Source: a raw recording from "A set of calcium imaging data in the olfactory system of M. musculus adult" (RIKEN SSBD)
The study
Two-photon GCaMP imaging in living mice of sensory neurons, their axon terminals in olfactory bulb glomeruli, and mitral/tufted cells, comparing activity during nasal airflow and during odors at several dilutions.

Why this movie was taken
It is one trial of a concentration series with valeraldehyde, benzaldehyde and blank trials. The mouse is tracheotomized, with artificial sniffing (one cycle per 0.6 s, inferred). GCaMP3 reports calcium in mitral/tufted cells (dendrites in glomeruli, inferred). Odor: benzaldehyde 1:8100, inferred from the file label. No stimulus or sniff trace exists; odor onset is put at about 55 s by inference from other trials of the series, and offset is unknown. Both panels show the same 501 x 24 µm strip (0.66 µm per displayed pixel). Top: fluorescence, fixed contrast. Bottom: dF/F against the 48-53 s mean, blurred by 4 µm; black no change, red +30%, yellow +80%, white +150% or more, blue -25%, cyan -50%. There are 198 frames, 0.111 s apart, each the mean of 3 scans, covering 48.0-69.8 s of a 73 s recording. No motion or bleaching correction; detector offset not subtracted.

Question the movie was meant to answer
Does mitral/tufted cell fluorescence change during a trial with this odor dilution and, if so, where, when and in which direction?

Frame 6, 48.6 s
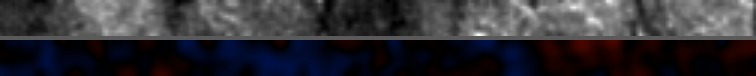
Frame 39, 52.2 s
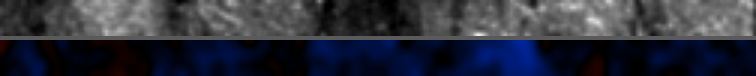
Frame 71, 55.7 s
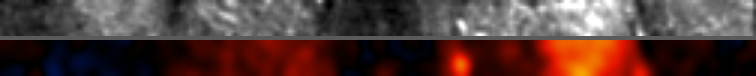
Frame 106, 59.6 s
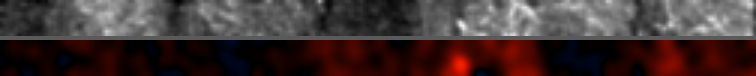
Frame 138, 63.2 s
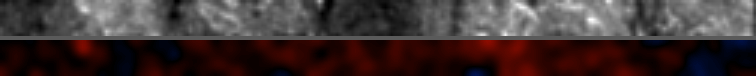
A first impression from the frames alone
Dominance passes from one glomerulus to its neighbor between the first and second odor sniffs. At 55.4 s both are raised. At 55.7 s the strong one is still high (about 40% mean) while the weaker one has fallen to about 8%. At 56.1 s, on the next sniff, the order has reversed: weaker about 36%, strong about 20%. It stays reversed at 56.6 s. This is more than different durations: the strong glomerulus outlasts its neighbor within the first cycle and then loses on the second. Guesses are rapid recruitment of intraglomerular inhibition in the strong glomerulus, faster receptor adaptation there, or lateral inhibition through short-axon cells as the weaker one strengthens. Relative activity would then change within one 0.6 s cycle, which could serve as a temporal code.

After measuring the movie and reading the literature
Two neighboring glomeruli swap rank after one sniff
In one trial with a faint odor, one glomerulus of the mouse olfactory bulb was the brighter on the first sniff and its neighbor from the second sniff on; the swap is real, but its cause is untested, the one-sniff timing was not seen in other trials, and changes of this kind over repeated sniffs are already known.

What cannot be tested comes first. There is no repeat of this dose, no imaging of sensory terminals and no receptor block, so neither cause nor temporal coding can be decided here.

The swap itself is real in this one trial. At 55.75 s the strong glomerulus S is at 68% and its neighbor W at 15%; at 56.08 s S is at 27% and W at 61%. The decoded bottom panel and undivided fluorescence agree. From sniff 1 to 2, mean S-W changes by -40; the most negative of 35 non-overlapping changes in the blank is -31, so it is beyond the sampled noise by a modest margin. From sniff 3 W's lead is no larger than noise. Shifts are at most 0.2 px, clipped pixels do not matter, and 5 of 5 slices across W behave alike. Averaging three scans blurs peaks but cannot make a swap lasting several frames. One thin strip may, however, misrepresent a whole glomerulus.

Part of the description is ordinary sniff phase. W follows the 0.6 s sniff without odor in 5 of 5 movies, and its odor peaks lie within 0.1 s of the extrapolated rhythm; the 55.7 s dip is its usual trough. S is not clearly sniff-locked. I had argued that S then merely decays passively. One exponential does fit, but most spontaneous events of S fall faster, so longer firing in S remains possible. For every indicator decay from 0.2 to 0.5 s, S drive falls from sniff 1 to 2 and W drive rises or is higher, but whether S is silent on sniff 2 depends on that choice.

The other movies limit the claim. The same sniff 1 to 2 reversal is in 0 of 4. In the 2 of 2 others with both glomeruli excited, S loses its lead after several sniffs, and at benzaldehyde 1:100 W leads first. At valeraldehyde 1:2700 S is sustained and W is reduced. S therefore fades early in 3 of 3 movies with W excited, and not in the one odor movie with W reduced. That fits input adaptation, inhibition within S, or lateral inhibition, and the odors differ too, so I rank these only loosely.

The nearest paper opened, PMC8059884, already reports that glomeruli adapt, follow or facilitate over inhalations and that their relative pattern changes over repeated sniffs. What is left is one unreplicated pair, and quicker fading at the weaker dose, which runs against that paper's average. The source paper was not found, so whether it plots this pair is unknown.

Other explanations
No rival was directly tested.
(a) Adaptation of sensory input to S (about 40%): for, S loses rank in 3 of 3 movies where both are excited; adapting input is published (PMC8059884). Against, the fall is quickest at the weaker benzaldehyde dose (sniff 2, versus after sniff 3 at 1:100), whereas that paper finds more adaptation at higher dose.
(b) Intraglomerular inhibition or refractoriness after a burst (about 30%): for, S shows spontaneous bursts (34% at 48.2 s, up to 50% in the blank), and L bursts once at the same onset (44%), then returns to its pre-odor level (-3.5% against -4.6%), so is not suppressed. Against, S responds on 2-3 successive sniffs at both 1:100 doses.
(c) Lateral inhibition between W and S (about 15%): for, S fades in 3 of 3 movies with W excited and is sustained in the 1 odor movie with W reduced. Against, odor and dose differ too; both are high together for more than a sniff at 1:100; S does not fall below baseline (minimum -2.1%).
(d) Chance spontaneous burst of S at odor onset (about 8%): against, 84% exceeds the largest blank event (50%), and it coincides with onset in W and L.
(e) Motion, bleed-through or display artefact (under 3%): see the artefact checks.
Remainder: mixtures of these, including odor plume changes between sniffs.

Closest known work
Nearest opened: PMC8059884 (passages read). Same: glomeruli responding to one odor show transient, sniff-following or facilitating patterns across inhalations; patterns decorrelate by the second 387 ms bin; in awake mice 'the relative patterns of glutamate signals across glomeruli changed from their initial pattern over repeated sniffs'. Differs: glutamate input as main signal, averaged trials, populations rather than a neighboring pair, more adaptation at higher dose. What is left as new: only this one pair in one trial, plus the unreplicated quicker fading at weaker dose.
PMC3610170 (passages read): mitral/tufted sniff responses modelled with a decay by sniff number; no neighbor swap in the passages read.
PMC6597857 (passages read): diverse timing and duration of single-inhalation responses.
Not opened, abstracts only: PMC8578712, PMC4672005, PMC6367436, PMC12236928.

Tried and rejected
Rejected: bleed-through from S, motion, choice of denominator, duplicated frames, clipping as cause of the swap.
Withdrawn from my first draft after a check: that passive indicator decay explains all of S's decline (most spontaneous events fall faster); that S is generally phasic (not at Var 1:2700); that S falls below W 'for good' at Bz 1:100 and Var 1:100 (S-W crosses back at about 60.8 and 61.5 s); that S is silent on sniff 2.
The first registration script failed on a library keyword and was rerun.
Projection or averaging: each frame is the mean of 3 scans (0.111 s), about 5 per sniff, so peaks are blurred and sub-frame order is lost, but a swap lasting several frames cannot arise from it. A single 24 um strip at one depth samples only part of each glomerulus, so rank may not hold for the whole. dF/F depends on the 48-53 s baseline and unsubtracted offset; undivided dF swaps too. The excerpt omits the first 48 s.

